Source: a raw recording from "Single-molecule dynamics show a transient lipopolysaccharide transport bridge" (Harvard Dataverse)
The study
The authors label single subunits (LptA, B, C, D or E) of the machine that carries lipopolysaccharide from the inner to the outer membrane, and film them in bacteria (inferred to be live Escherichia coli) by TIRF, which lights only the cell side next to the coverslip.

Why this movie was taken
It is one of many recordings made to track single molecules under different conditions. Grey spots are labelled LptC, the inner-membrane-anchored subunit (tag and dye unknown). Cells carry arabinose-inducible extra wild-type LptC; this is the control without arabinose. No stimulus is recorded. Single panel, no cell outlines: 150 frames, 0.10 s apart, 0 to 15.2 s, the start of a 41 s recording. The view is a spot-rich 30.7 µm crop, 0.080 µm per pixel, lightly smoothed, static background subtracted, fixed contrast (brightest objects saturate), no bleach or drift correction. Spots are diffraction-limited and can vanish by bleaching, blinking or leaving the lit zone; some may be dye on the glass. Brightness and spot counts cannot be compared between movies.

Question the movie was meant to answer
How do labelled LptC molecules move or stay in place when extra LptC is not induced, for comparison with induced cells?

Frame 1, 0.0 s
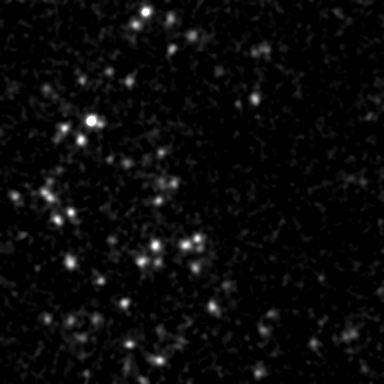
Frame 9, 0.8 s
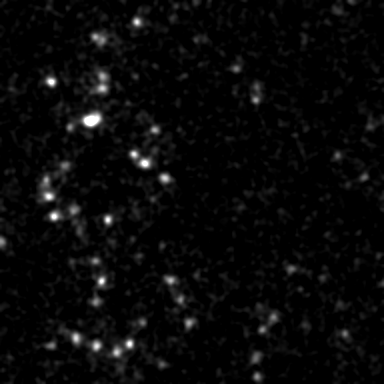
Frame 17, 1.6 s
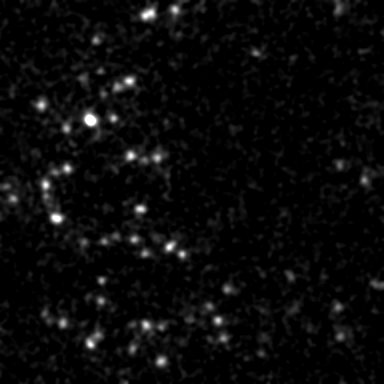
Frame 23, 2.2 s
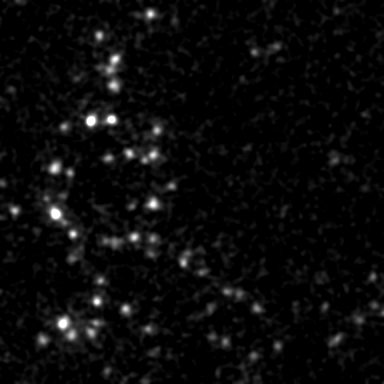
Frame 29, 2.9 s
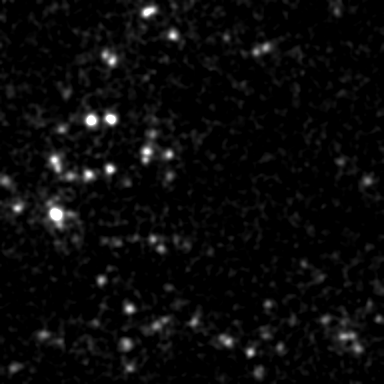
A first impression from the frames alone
One small membrane patch is repeatedly occupied by LptC for most of the movie. The sampled frames show a spot at nearly the same place, within roughly 0.3-0.4 µm by eye, at 0.0, 0.8, 1.6, 2.2-4.4, 5.2, 6.0, 6.4, 6.9, 8.7-9.5, 10.4-11.2 and 13.0 s. It is clearly unlit at other times, such as 4.7 and 7.8 s. The notes describe these visits as separate events. Together they suggest a preferred site. Inference: the site could be a long-lived bridge or LptD cluster that holds successive LptC copies, one patch of blinking dyes, a cell pole that sits closest to the glass, or chance in a crowded arc. A site that keeps refilling would reveal the anchor even when each dye lasts only a short time.

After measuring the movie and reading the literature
Busy cell patch, no proof of refilled docking
Labelled LptC spots often appear in one small area of this movie, but once broken-up tracks are joined only about three of ten visits fall on the same point, which is no more than crowding gives.

First, what could not be tested: whether successive visits are different LptC molecules, whether LptD lies beneath them, and where the cell edge is. This movie has no second colour, outline or membrane marker, and only 15 of 41 s were available.

LptC is anchored in the inner membrane and helps form the bridge that carries LPS outward. An anchor refilled by successive LptC copies should bring spots back to one point. The first reader proposed such a point at the lower end of an arc.

The area is busy: it is the most occupied patch of this movie, 99 of 150 frames, with real dark gaps. About 22 lit frames come from one very bright event.

The decisive test is whether separate visits share a point more often than crowding gives. Counting stationary track segments, six fell within 120 nm (p=0.009 or lower), which favours the first reader. But several were consecutive pieces of one long track. After joining pieces, three of ten visits fall within 120 nm, no more than in jittered data (p=0.54 and 0.40) and no more than elsewhere in the arc. Joining biases somewhat against an excess. The method finds five injected same-point visits in 99% of trials but three in only 10%, so a weakly refilled point remains possible.

The explanation I favour is a bright, crowded stretch of cell surface with some long-lived or re-blinking dyes. Diffuse signal there is about twice the arc median and events are slightly brighter, but cell geometry is inference. Blinking alone makes points recur: in one outlined movie 15 of 19 revisited sites lie off the cells. In the other, 25 of 26 lie on cells, so glass-bound dye is not a general answer. Busy patches above a loose null occur in all six movies examined.

Processing could contribute. Smoothing and 100 ms averaging merge neighbouring spots; saturation blurs the position of the brightest event; two-dimensional projection stacks curved membrane into one place; and the crop was chosen for many spots. Background subtraction and the fixed contrast prevent brightness comparison between movies.

The source paper could not be opened, and its record mentions no revisited sites. The nearest opened paper, PMC11898776, places LptD around the whole periphery and LPS transport along the body; PMC7536177 documents false clusters from blinking. The hotspot is seen; its reading as one refilled anchor is not supported, and nothing new remains.

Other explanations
1) A few dyes blinking at fixed points (about 20% as main cause). For: the visits at frames 124-133 and 137-150 lie 43 nm apart; off the cells in no-30ul-003, 15 sites recur, 8 of 15 with SD at or below 50 nm and 12 of 15 below 100 nm; PMC7536177 reports blinking over seconds. Against: 7 of 10 joined visits lie elsewhere.
2) One anchor refilled by successive LptC (about 3%). For: 3 of 10 visits within 120 nm; tightly revisited on-cell sites exist in ara-0115-005 (SD 23, 66 and 73 nm). Against: not above the null, and identity of successive molecules is unknown.
3) A broader zone rich in LptD or several anchors (about 5%). For: highest occupancy. Against: event length does not differ from the arc (median 5.5 v 4 frames, p=0.19).
4) Stage drift (about 2%): the bright object moves no more than about 0.3 px to frame 83, and one spot is stable to 0.1 px between frames 51-100 and 101-150; two other spots shift by 1-2 px, so local cell motion is not excluded.

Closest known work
Nearest opened: PMC11898776 (passages): same machine in E. coli; LPS transport is seen along the body and at midcell, not at old poles, while LptD-Halo is around the periphery. It differs in following bulk LPS and LptD, not single LptC revisits. PMC7536177 (passages): dye blinking over seconds gives false clusters; same confound, other proteins and cells. Source PMC10842706: tried, not openable; its title reports a transient bridge. Nothing is left as new from this movie: recurrence at a point is not shown above crowding.

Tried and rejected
Withdrawn from my first draft: (a) the 0.7 x 0.9 µm spread and SD near 0.22 µm as proof against one point; the spread depends on the search radius (RMS 91 to 384 nm for radii of 240 to 720 nm); (b) comparison with 20-50 nm off-cell emitters as 'mostly': it is 8 of 15; (c) brightness p=0.0002, which counted frames as independent; per event p=0.04; (d) longer events at the site, p=0.19; (e) 'only the last pair coincides': several event centroids lie within about 100 nm. Gaussian fits to the saturated event failed. Whole-image shift of 2.7 px in the last third disagrees with individual spots. Pair excess at 0.12 µm occurs in 6 of 6 movies (ratio 2.8-15) but may be blinking or split tracks. The joining step removes close pairs from the data but not from the jittered null, so its p values lean against an excess.

